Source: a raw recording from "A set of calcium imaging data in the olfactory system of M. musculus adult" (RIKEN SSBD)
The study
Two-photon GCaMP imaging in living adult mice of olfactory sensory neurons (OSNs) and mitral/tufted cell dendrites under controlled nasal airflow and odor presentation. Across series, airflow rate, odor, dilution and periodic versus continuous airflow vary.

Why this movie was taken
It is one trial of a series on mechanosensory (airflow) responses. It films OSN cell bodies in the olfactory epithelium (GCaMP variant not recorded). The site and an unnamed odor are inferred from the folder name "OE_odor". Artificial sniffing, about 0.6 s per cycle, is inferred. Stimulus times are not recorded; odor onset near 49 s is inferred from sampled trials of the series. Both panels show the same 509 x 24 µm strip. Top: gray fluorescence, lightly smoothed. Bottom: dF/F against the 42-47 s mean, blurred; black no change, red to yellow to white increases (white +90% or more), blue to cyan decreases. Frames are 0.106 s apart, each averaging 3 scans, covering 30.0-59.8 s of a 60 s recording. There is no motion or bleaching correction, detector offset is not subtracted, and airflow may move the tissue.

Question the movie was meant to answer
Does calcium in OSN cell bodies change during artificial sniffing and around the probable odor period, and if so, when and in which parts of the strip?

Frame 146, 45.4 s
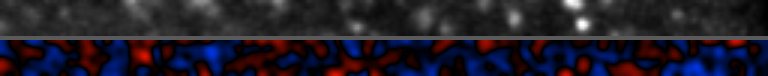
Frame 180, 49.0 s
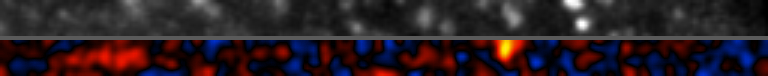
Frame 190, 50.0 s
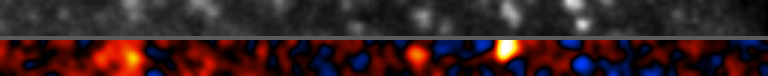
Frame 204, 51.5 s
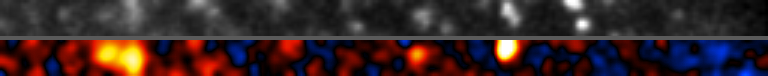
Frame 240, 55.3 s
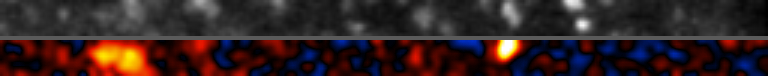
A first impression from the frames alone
Recruitment order does not follow position along the strip. Seen: the patch is already clearly raised at 48.7 s, when the broad dim region is not convincingly so. The broad region is raised by 49.0 s, and the third site joins near 49.3 s. The third site lies between the first two, and much nearer the patch, yet starts last. Inference: a single odor front moving along the strip cannot produce this order, so receptor affinity, local mucus access or different triggers (pressure first, odor later) are better candidates. The smaller amplitude of the late site could also delay its detection above noise.

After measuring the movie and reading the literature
One weak nose spot lights up late
In one recording from a living mouse nose, a weak spot of smell cells brightens later than its strong neighbour, but whether it is truly the last to start or simply rises more steeply cannot be settled, and varied timing among smell cells is already known.

What cannot be tested comes first: one trial, no repeats, no dose series, no valve or pressure record. Cause is therefore untested throughout, and the tests that could be run went partly against the finding.

Near 48.3-49 s, five sites in this strip of olfactory epithelium begin a slow calcium rise, while three of three silent control spots stay flat. The first reader saw the patch first, the broad region second and a weak site between them last.

Seen: the weak third site lags the patch. If it were a smaller copy of the patch it should have risen about 11% by 49.0 s; it rose 2%, and 0 of 160 baseline windows dip that far. A scaled patch planted in 24 silent spots never gave the observed 0.4 s lag.

Not established: that it starts last. It is later than two of four other sites nominally and one of four after correction. The broad region is two foci about 13 um apart. The right one starts with the patch (lag 0.05 s, P = 0.37) and only climbs more slowly; the left one lags the patch by 0.30 s and is not separable from the third site (P = 0.17). Fitted start times do not separate the third site from the patch (P(later) 0.87), and at half-rise the broad foci come last. Nor is a late start the only reading: the patch trace raised to power 1.9, with no lag, nearly fits (chi2 50.6 against 43.6), as a steeper dose response would.

Could the processing have made it? Each frame averages three scans over 0.106 s, so timing within a frame is blurred, but a 0.4 s lag is about four frames. The blur is a few micrometres and the sites are 59 um apart. The colour scale and amplitude do explain the apparent patch-before-right-focus order. The strip cuts the patch at its upper edge, the first 30 s are missing, and depth movement is unseen. Sideways shift was small at onset, 0.16 px later; regression kept the lag.

The argument against a front fails as a test: simulated mouse olfactory airflow would cross 250 um in under 10 ms, a tenth of a frame. Affinity, mucus access and pressure triggers are not distinguished here.

The likeliest account, by inference from print, is ordinary diversity among sensory neurons. The nearest paper opened reports highly diverse, trial-stable OSN waveforms within one field; another reports latency varying from cell to cell. The probable source paper could not be opened. What remains is one late or steeper site in one trial.

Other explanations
Simple amplitude-limited detection (linear copy, same start): rejected for third vs patch, nominal only for third vs right focus (1.6-2.75%, not surviving correction), sufficient for patch vs right focus. About 10% for the third site overall.
Local mucus or cleft access (15-25% as a contributor, overlapping the main account): could delay by tenths of a second (inference); untested.
Recruitment one sniff later (about 15%): the lag is below one 0.6 s cycle; sniff times are not recorded.
Pressure first, odor later (about 5%): no direct test possible. The 1.6-1.7 Hz rhythm carries 0.43, 0.68 and 0.42 of the variance in global, x~582 and x~357 traces but 0.01-0.06 in responding sites, and is present in image shifts, which fits motion.
Travelling odor front (under 3% as an account of 0.1 s-scale order): simulated natural mouse olfactory airflow is 0.03-0.14 m/s, so 250 um takes about 2-8 ms, under a tenth of a frame. The order neither supports nor refutes a front.
Motion (about 5%): shift at 48-49.5 s is 0.03 px or less, but a sideways shift of 0.16 px exists at 50-53 s, and part of that may be the responses themselves. Regression leaves 0.40 s. Movement in depth cannot be excluded.
Display and averaging (under 5% for third vs patch): see full report.

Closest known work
Nearest: PMC7335155 (opened), Nat Commun 2020: calcium kinetics across OSN somata in one epithelial field are "highly diverse" and each cell's waveform is stable across trials. Same: tissue, compartment, in vivo two-photon GCaMP. Differs: freely breathing mice, known odors, repeats.
PMC9354957 (opened), 2022: among 410 OSNs in one field, "the waveform and response latency varied from cell to cell", read there as multiple OSN subtypes. Differs: freely breathing, methyl tiglate; no position analysis in the passages read.
PMC6597857 (opened): OSN axon onset after artificial inhalation, 197-321 ms across 88 glomerulus-odor pairs, odor specific. Differs: bulb terminals; spread smaller than 0.4 s.
PMC6397951 (opened): juxtaglomerular onset spread about 150 ms, attributed to OSN input. Differs: bulb interneurons.
PMC12125470 (opened): simulated mouse olfactory airflow.
PMC8260259 (tried): not in the open collection.
Left as new: only this one site's timing under artificial sniffing, in one trial; not a new principle.

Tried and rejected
Brightness, image shift and neuropil as cause of the third site's lag to the patch: regression and ring subtraction leave 0.35-0.40 s. Region placement: 15 of 15 give 0.40-0.45 s. Linear amplitude delay for third vs patch: rejected by simulation and by planting signals in 24 silent spots. Patch before right focus: not supported. Third last of all sites: not established. Zero-lag power transform: NOT rejected. Saturating-exponential fits dropped: the broad-region fit hit its time-constant bound. Formal lag intervals in a check are too narrow; simulated and planted spreads should be used.

